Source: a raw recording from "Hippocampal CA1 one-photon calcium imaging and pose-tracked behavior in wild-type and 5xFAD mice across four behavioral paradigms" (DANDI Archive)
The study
The authors imaged dorsal CA1 through a GRIN lens with a head-mounted miniscope in open-field and contextual fear tasks. In the plain open field and fear task, wild-type and 5xFAD (amyloid Alzheimer's model) mice received saline or the NMDA-receptor blocker MK-801. The collection is for asking how CA1 cells represent place, movement, objects and context across days, genotypes and treatments.

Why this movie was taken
It is one recording of many, not chosen for its content. Mouse F05, a 12-month-old 5xFAD male, explores a round 98 cm arena on day 3 of 3, one day after MK-801 (0.3 mg/kg); no injection today. GCaMP6s brightens as calcium rises in active neurons. Left: fluorescence, fixed contrast. Right: local dF/F above each pixel's 30th percentile, diffuse background removed, black 0 to white +29.5%; field-wide changes show only on the left. The 59.43 s clip starts 255 s into the session; each of 178 frames averages 10 (about 0.34 s), 2.53 µm per pixel. The source video was motion-corrected and lossily compressed, leaving blocky texture. Scored behaviour: mean speed 14 cm/s at 2-4 s and 6 at 4-6 s, 0-1 from 6 s; by the wall 2.2-10.5 s, otherwise middle zone; motionless 28.7-29.7 s.

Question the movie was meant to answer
Which local spots in CA1 change in fluorescence, when and where, and does this vary with the mouse's movement or position?

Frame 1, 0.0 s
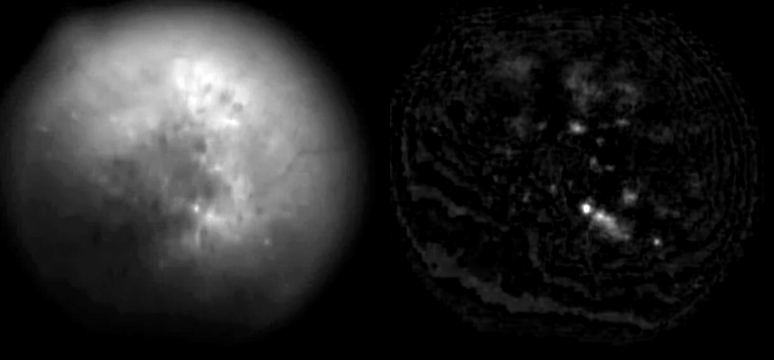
This is dorsal CA1 in a freely moving 5xFAD mouse, where pyramidal neurons lie in a thin sheet under the GRIN lens. When a neuron fires, especially in a burst, calcium enters through voltage-gated channels and binds GCaMP6s, which brightens within a few hundred milliseconds and fades over a second or more, so the signal trails the spikes. Most spots are probably pyramidal cells, but the CAG promoter is ubiquitous and can also label some astrocytes (PMC8426581), and interneurons cannot be excluded. In healthy CA1, many pyramidal cells fire in particular places and run speed modulates the network. At 12 months, amyloid pathology in this line is usually advanced; in younger 5xFAD mice, other work reports hyperactive CA1 cells in slices (PMC8204558) and less stable place coding (PMC13558906). The recording asks whether local activity follows the mouse's run to the wall and its later near-stillness. MK-801 was given yesterday, so acute NMDA-receptor block is probably mostly over.

At this moment the mouse is in the middle zone, and activity is sparse. One compact, soma-sized spot is well above its own baseline, probably a neuron that has just fired. Beside it, an elongated patch roughly 100 µm long is too large for one cell body; it may be several neighbouring cells, or processes blurred by out-of-focus light. A few weaker spots are scattered nearby. Dark gaps and a thin branching line in the raw fluorescence are probably blood vessels absorbing light. A single frame cannot link any spot to position.

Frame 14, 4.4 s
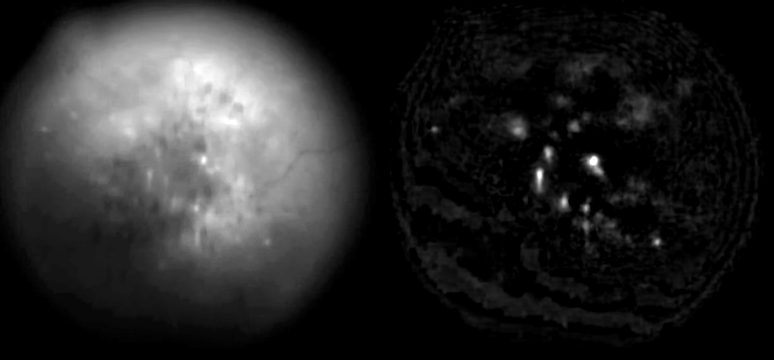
CA1 hands activity from one small set of cells to another as the mouse runs and reaches the wall. The neuron that was active first stays bright through about 2.4 s and then dims, as expected when firing stops and calcium is pumped out. The elongated patch beside it fades from the start, so the two are probably separate sources. Between 2.4 and 2.7 s, during the fast run and just as the mouse comes to the wall, a second neuron flares about 120 µm away. Its short tail may be a proximal dendrite or an overlapping neighbour.

Then, across the darker central region, one broad spot rises by 4.0 s and three more, one of them elongated, switch on together between 4.0 and 4.4 s as the mouse slows. The second neuron holds its shape, so tissue motion is unlikely to explain them. Their near-simultaneous rise suggests shared input, perhaps tied to place, slowing or a brief network burst. Over the same seconds the whole field brightens by about 9%, which could be summed out-of-focus activity following the run, although blood flow or focus could contribute. A single pass cannot separate these.

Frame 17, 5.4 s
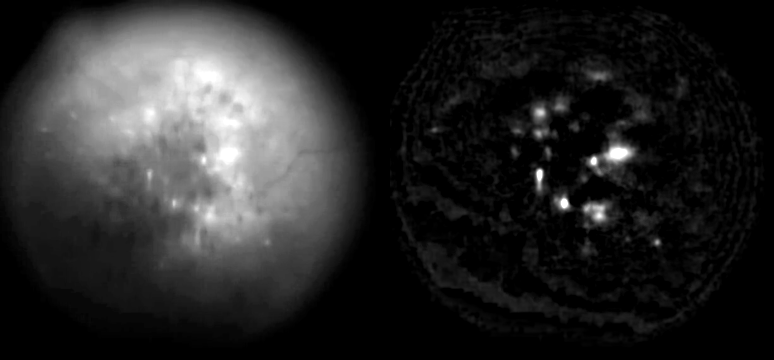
CA1 keeps recruiting new cells as the mouse slows beside the wall, and they come on in sequence rather than in one volley. The neuron active during the run dims steadily but keeps its faint tail, consistent with firing having dropped and calcium being cleared. Across the darker central region, the spots that rose together now diverge. The elongated one and a round, soma-sized one strengthen by 4.7-5.0 s and stay bright, while the weaker ones fade. A further group of small spots joins on that side by 5.0 s, and its leading member is still rising at 5.4 s. That weakens the idea of a single brief network burst.

A lobed cluster emerges from 4.7 s beside the neuron that opened the clip. By 5.0 s, a broad patch appears about 75 µm from the fading neuron and becomes the strongest signal by 5.4 s, plain in the raw fluorescence too. At about 70 µm long, it is probably blurred overlapping cells or one bright neuron slightly out of focus. The whole field also reaches its brightest at 5.4 s, so recruitment is riding on a general rise. Progression through place fields or a response to deceleration could each produce this turnover.

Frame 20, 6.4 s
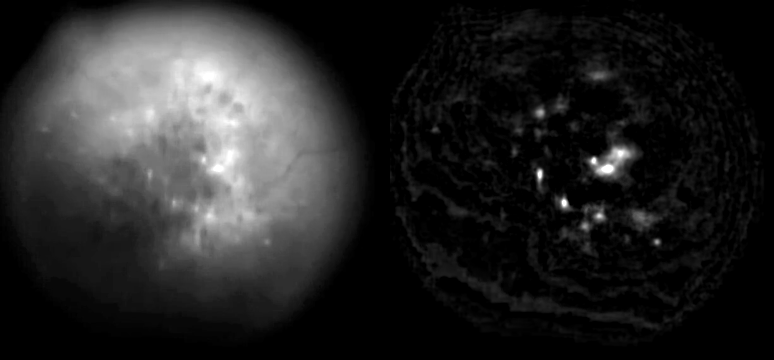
CA1 passes its strongest activity to a neighbouring source as the mouse comes nearly to rest beside the wall. The broad patch that dominated at 5.4 s shrinks and dims, consistent with reduced firing and calcium clearance. About 45-50 µm away, a second source emerges at 5.7 s and is the brighter of the two by 6.0 s. Surrounding spots hold their positions and the old patch persists, so these are probably different cells rather than one shifted by tissue motion. As the old patch fades, a small core remains in a halo, which fits a neuron with scattered or out-of-focus light around it.

Elsewhere, the lobed cluster shrinks to a compact core with a weak spot beside it, and a faint diffuse patch develops farther out. The elongated and round spots lose about a third of their signal within the second, although the display ceiling makes them look steadier, so their firing has probably fallen too. The new source's rise begins around the final slowing, so complete stillness need not have triggered it; place remains an alternative.

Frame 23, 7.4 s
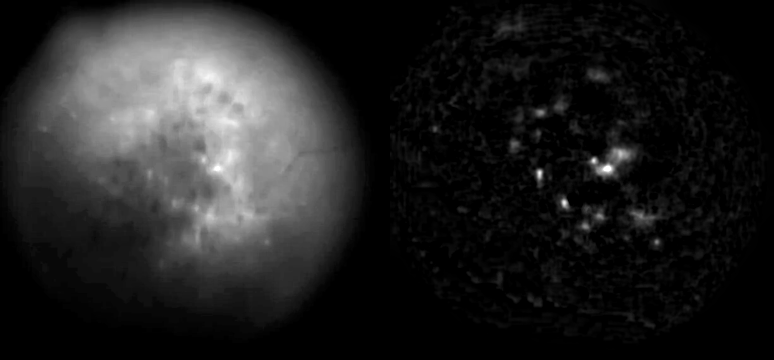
CA1 is quieting while the mouse stays almost still by the wall: the earlier rapid turnover slows, and nearly every active cell dims. The newest source is the exception, near its maximum until about 7.1 s and only starting to fall by 7.4 s, while its older neighbour shrinks further to a weak core and halo. The elongated and round spots dim while holding their shapes and positions, as expected if firing has dropped and calcium is being cleared. The slow, graded fall is typical of GCaMP6s, although some residual firing could be prolonging it. The whole field darkens with them, by about 9% over this second, so a general signal subsides along with the individual cells.

Recruitment has not stopped entirely. A faint, roughly soma-sized spot about 100 µm from the elongated one emerges by 6.7 s, is clearer at 7.1 s and persists, so a weakly active neuron is likely. The diffuse outlying patch also persists.

Fewer new cells once the mouse stops would fit place- or speed-related drive during the approach, but one stop cannot separate those from chance timing.

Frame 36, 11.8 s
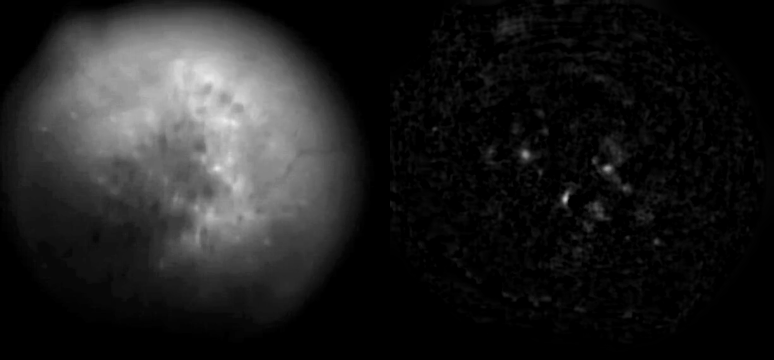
CA1 goes on quieting after the stop, then reactivates a few cells while the mouse barely moves. The elongated spot and the weaker ones near it fade by about 10.4-11.1 s, as does the outlying patch. The source recruited at the final slowing remains visible at 11.8 s, at about half its peak. More than four seconds of decline is slow for one GCaMP6s transient, so some firing probably continued. Whole-field fluorescence keeps sinking too, so the general signal raised around the run is subsiding.

Next to the round spot, which had nearly faded by 9.4 s, a new signal appears by 10.4 s, strengthens by 11.1 s and then falls. It is longer and curved, and its centre lies about 14 µm away, so an adjacent cell is somewhat more likely than the same neuron firing again with a dendrite visible. By 11.8 s a separate soma-sized spot lights up, about 40 µm from where the faint late recruit had been.

Running is therefore not needed for recruitment here. The mouse is scored as leaving the wall zone at 10.5 s, so a small shift in place is possible; ripple-related firing at rest is another, unmeasured, candidate.

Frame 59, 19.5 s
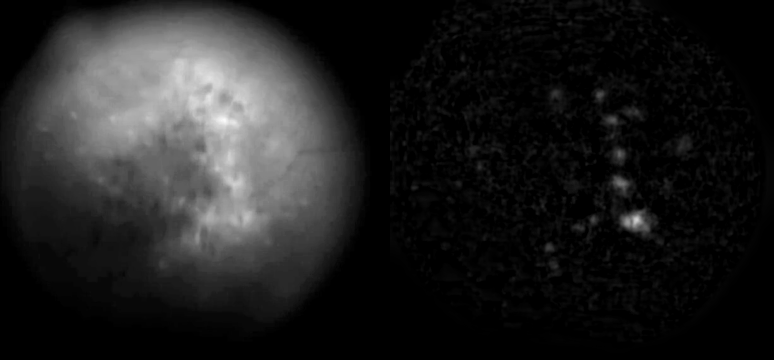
CA1 keeps changing its active cells although the mouse barely moves, so the lull after the stop now looks temporary rather than a sustained effect of stillness. The source recruited at the final slowing fades out by about 15 s. The curved signal fills out by 13.1 s into a lobed patch about 45 µm wide and lingers past 16.8 s; its second lobe rises separately, so overlapping cells, with vessel shadows as an alternative, now explain it better than a dendrite.

Between 13.1 and 13.8 s, two sources about 140 µm apart appear. The compact one fades by about 17 s, while the broader one weakens but persists. Weaker neurons follow elsewhere. A diffuse patch present since about 15 s gains a bright core by 19.1-19.5 s, plain in raw fluorescence too, probably a neuron or cluster newly firing strongly.

Running cannot drive this turnover, and large changes of place are unlikely. Head movements, ripple-related firing or amyloid-related hyperactivity remain possible, but none is tested here.

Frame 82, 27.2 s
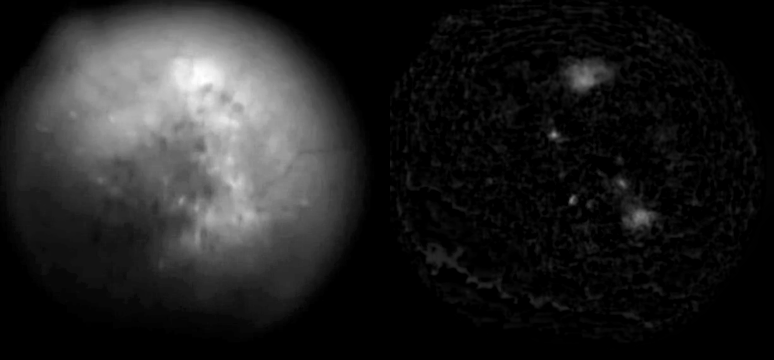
Central CA1 cells now take over in rapid succession while the mouse barely moves. A soma-sized neuron is lit by 20.5 s. By 22.2 s it has dimmed, and a different cell about 35 µm away flares very brightly, clear in raw fluorescence too. That cell fades over about 5 s, as expected if a burst ended and calcium was cleared. By 23.5 s an elongated source about 105 µm from it lights up, just as a spot that had weakened brightens again with a neighbour, so some cells re-fire within seconds. Another compact cell follows by 25.2 s.

The cluster that had gained a bright core dims, then looks broader and partly recovers by 26.9 s, suggesting repeated firing. Between 26.2 and 27.2 s a patch roughly 120 µm wide brightens where only a faint haze had been. It is far too large for one soma, so it is probably several cells or activity out of focus. Its rise precedes the scored motionless second, so complete stillness did not trigger it.

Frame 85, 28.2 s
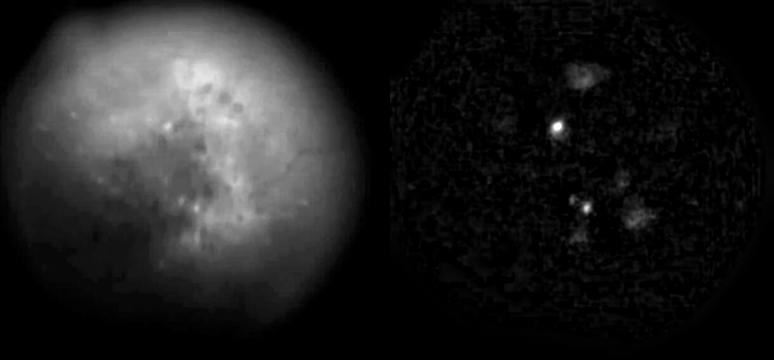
CA1 moves from broad, diffuse activity to two intense, soma-sized sources, probably two neurons bursting in quick succession. The first flares between 27.5 and 27.9 s and strengthens further by 28.2 s. It is centred about 20 µm from the weak spot that preceded it, while other sources hold position, so an adjacent cell is likely. It sits instead exactly where a compact source was lit at about 13.4-16.5 s, so that same cell has probably fired again. About 220 µm away, the second appears by 28.2 s, some 40 µm from a small cell that is now weakening. It coincides with the neuron that was bright when the clip opened, so this too is probably re-firing. Both are visible in raw fluorescence.

The large patch and the broad cluster fade gradually, consistent with falling calcium. The whole field darkens by about 6% over the same second, but a general change like that would not explain such compact, staggered flares.

Both flares precede the scored motionless second, so complete stillness did not trigger them.

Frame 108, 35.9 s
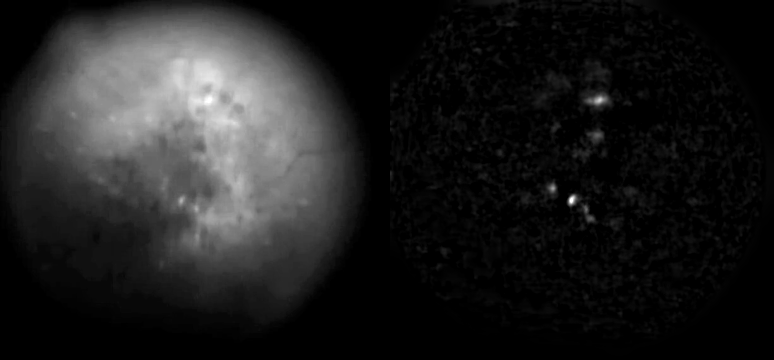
CA1 again replaces one small set of active cells with another while the mouse stays nearly still. The first of the two bursting neurons dims steadily from 28.2 s and is gone by 35.9 s, probably after firing dropped. The second strengthens to about 28.9 s and is still bright at 30.9 s, then shrinks, so its firing probably lasted longer.

The small cell about 40 µm from that second neuron, weakening at 28.2 s, returns at the same spot by 33.2 s and is the strongest source by 33.6 s. This is good evidence that one cell re-fires within seconds.

Another source appears by 28.9-29.5 s beside the fading large patch. It dips, recovers by 31.6 s and is elongated by 33.9 s, perhaps because a neighbour has joined it. A weaker source about 90 µm away follows by 32.9 s.

The scored motionless second brings no field-wide silence or volley, and turnover continues afterward.

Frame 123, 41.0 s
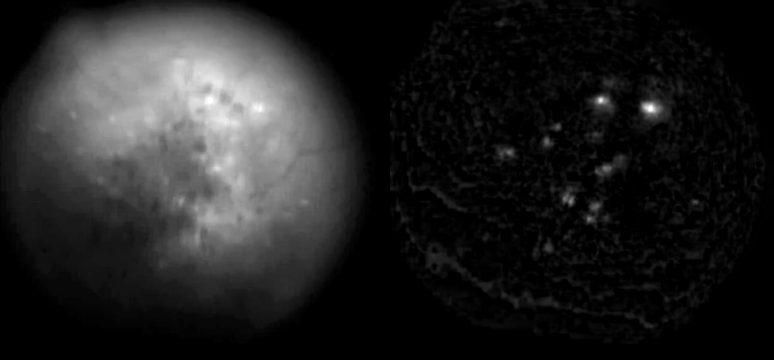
CA1 recruits cells in two waves while the mouse stays nearly still, adding to the evidence that this turnover does not need running. At 36.9 s a lower spot and a diffuse central patch appear. By 37.6 s an intense, soma-sized neuron has flared across the dark central region, at the same site as the first burst of 27.9 s, so it has probably fired again. Just then two compact cores about 45 µm apart emerge along the central patch, probably neighbouring cells over blurred activity. Another spot follows by 38.3 s, and most then dim through 39.3 s, as falling firing and calcium clearance predict.

The second wave begins by 39.6 s. The long-lasting elongated source sharpens into a bright core, probably one of its cells re-firing, and by 40.3 s a neuron about 130 µm away lights up and becomes the strongest, plain in raw fluorescence. The cell that re-fired at 33-34 s declines slowly and still holds about a third of its peak at 39.3 s, so some firing probably continued.

Shared input, such as ripples, is possible but unmeasured.

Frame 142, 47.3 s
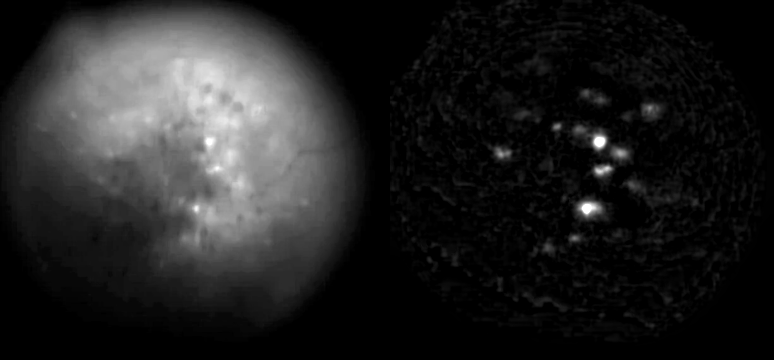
CA1 re-fires several earlier sites in its central group, then recruits two strong sources while the mouse stays nearly still. By 42.0 s two cores about 45 µm apart flare. They do not match the pair of 37.6 s; they sit on the broad patch and the neighbouring source that dominated when the mouse slowed at 5.4-6.0 s, so cells active at the stop are probably firing again without any run. Both dim by 44.3 s, but then they separate: the lower brightens again from 44.7 s as a two-lobed source, its added lobe about 20 µm away at one of the sites lit near 37.6 s, while the upper keeps fading until a partial recovery at 47.0-47.3 s. Near neighbours therefore do not simply share one drive.

The neuron that was strongest at 41.0 s fades slowly into a halo over six seconds, suggesting some continued firing. The cell that burst at 27.9 and 37.6 s flares yet again by 45.3 s and weakens.

By 47.3 s two intense sources about 175 µm apart dominate, both plain in raw fluorescence. The upper grows from a weak spot seen from 45.7 s, and both jump between 46.7 and 47.0 s. The lower matches the neuron that opened the clip. A more distant spot also returns, so shared input is possible, but coincidence is not excluded.

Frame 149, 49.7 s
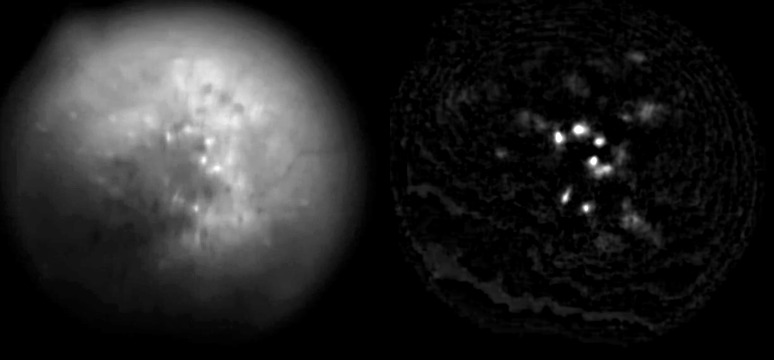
CA1 recruits central cells one after another over about two seconds while the mouse stays nearly still. The two intense sources dim steadily from 47.3-47.7 s but remain visible, as expected when firing falls and calcium clears. An elongated source about 60 µm from the lower one emerges at 47.7 s, is bright by 48.3 s and weakens by 49.7 s; it may be a soma with a process or two overlapping cells. By 48.3 s a compact neuron has joined about 35 µm from the two-lobed source, which persists. It coincides with the neuron that flared during the run at 2.7 s, so a cell active on the run is probably firing again at rest.

From 49.4 s two more sources rise and are the strongest by 49.7 s. One sits on a spot weakly active since 47.3 s; the other is about 30 µm from a separate faint spot, so probably a different cell.

This staggering is too slow for one ripple, which typically lasts 40-100 ms (PMC12711197), though successive ripples or changing input could produce it. The whole field begins to brighten from 49.0 s, so the faint new diffuse patch may be part of that general rise.

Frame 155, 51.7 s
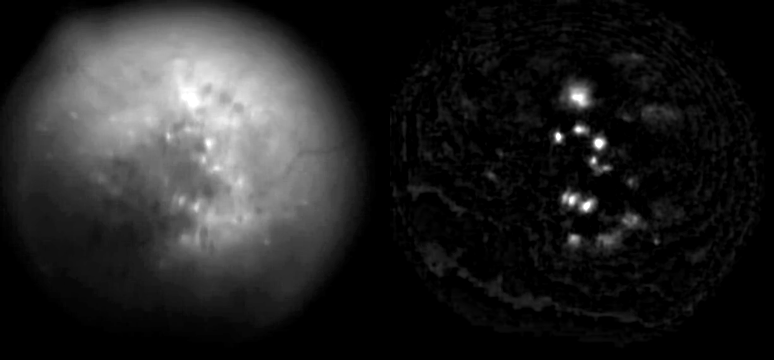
CA1 recruits a new source while two earlier sites light up together again, all while the mouse stays nearly still. The two sources leading at 49.7 s diverge: one dims from about 50.0 s, while the other strengthens until about 50.4 s and then fades, so their firing was not tightly matched.

By 51.0 s a broad glow rises about 100 µm from them, and by 51.4 s it has a bright core, plain in raw fluorescence. Its halo suggests one or more strongly active cells slightly out of focus.

At 51.4 s the two sources about 175 µm apart that dominated at 47.3 s both brighten again. This repeated pairing makes shared input, such as a reactivated ensemble, more plausible, though two coincidences do not prove it. The lower source's peak has also moved about 8 µm toward a close neighbour that flared at 22.2 s, and it has a side lobe, so that neighbour may supply part of the signal. By 51.7 s the fading elongated source nearby has become a doublet, and the added cell sits where one fired strongly at 33.6 s. A weaker spot farther below also appears.

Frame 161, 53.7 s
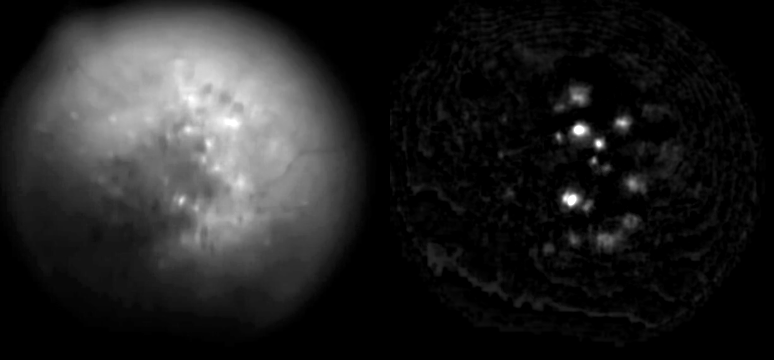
CA1 sustains one group of cells, then shifts activity to three other sources while the mouse stays nearly still. The lower doublet fuses into one intense source by 52.0 s and stays bright through 53.7 s. That is probably two close neurons whose signals overlap, with firing continuing rather than ending after one burst.

The two cells that re-brightened together at 51.4 s now part ways. The lower, beside the doublet, fades almost completely, while the upper holds until about 52.7 s and dims less. They may share a trigger, but their firing does not stay matched. The haloed source also declines from about 52.7 s, consistent with calcium clearing.

From 53.1 s a weakly lit neuron about 60 µm from the upper cell brightens in place and rivals the former doublet by 53.7 s, so it has probably re-fired. A source about 110 µm from it rises alongside, also plain in raw fluorescence, and a more diffuse one follows. Whole-field fluorescence is rising again by then, so the faint haze nearby could belong to that general change.

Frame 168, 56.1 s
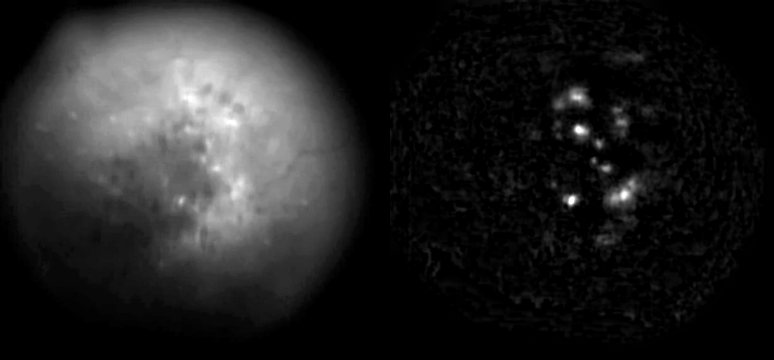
CA1 brings in a new local group while two earlier sources keep going, again with the mouse nearly still. About 130 µm from the former doublet, a two-lobed patch emerges by 55.1 s and gains a bright core by 55.4 s, plain in raw fluorescence too. It spans roughly 90 µm and reaches a diffuse source already lit at 53.7 s, so several neighbouring cells have probably joined, with one firing hardest. It holds through 55.7 s and dims slightly by 56.1 s. Whole-field fluorescence peaks at about 54.7 s and falls while the patch brightens, so the patch is not simply part of a general rise.

The former doublet loses its side lobe and narrows to one compact core, supporting two close neurons, one of which has quieted. The neuron that re-fired at 53.1 s weakens only gradually, so its firing probably continued, while its partner 110 µm away dims and breaks up: a shared onset again did not mean matched firing. Meanwhile the uppermost diffuse source sharpens from 55.4 s, and a weak central spot strengthens.

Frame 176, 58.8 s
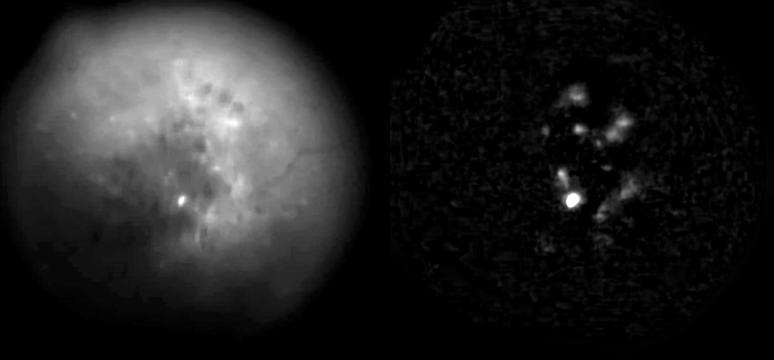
CA1 concentrates its activity in one cell that bursts again, while the group recruited at about 55 s winds down and the mouse stays nearly still. The compact core left from the former doublet is almost steady until 57.8 s, then triples by 58.4 s without leaving its site and stands out in raw fluorescence. Calcium was still raised there, so this is probably a strong burst added to ongoing firing, although its close neighbour could be contributing again. By 58.8 s an elongated spot about 70 µm away, barely visible at 58.4 s, points toward it. It matches an elongated source lit at 23.5 s, so it is more likely another cell re-firing than a dendrite of the burster.

The two-lobed local group stays bright until 56.4 s and then fades over more than two seconds, as a spot at its lower end brightens from 57.4 s. The neuron that re-fired at 53.1 s dims further. Its former partner gains a second lobe by 58.8 s, probably as a neighbour joins, so the pair again goes separate ways. With the mouse scored at 0 cm/s in the same zone, neither speed nor zone readily explains this turnover.

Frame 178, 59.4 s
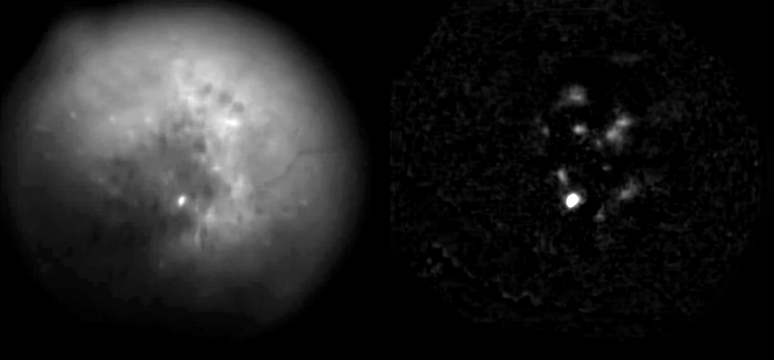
CA1 ends the clip with one neuron still strongly active while most activity around it winds down, and no new source joins. The cell that burst again at 58.4 s stays bright in raw fluorescence through 59.4 s, slipping only about 5% from its peak, so its firing probably continued or its large calcium load is clearing slowly; dF/F is at its display ceiling there and hides that small decline. The elongated spot beside it loses about a third of its signal in the same 0.6 s but is still visible. That faster fall favours a separate, briefly active cell over a dendrite of that neuron, although dendritic calcium can clear faster than somatic calcium.

The local group recruited near 55 s loses the signal joining its two ends, supporting several cells rather than one. The two-lobed source that formed by 58.8 s nearly holds its level.

Over the minute, cells kept turning over and re-firing long after running stopped. Neither speed nor arena zone accounts for that, but finer place coding, ripples and genotype effects remain untested.

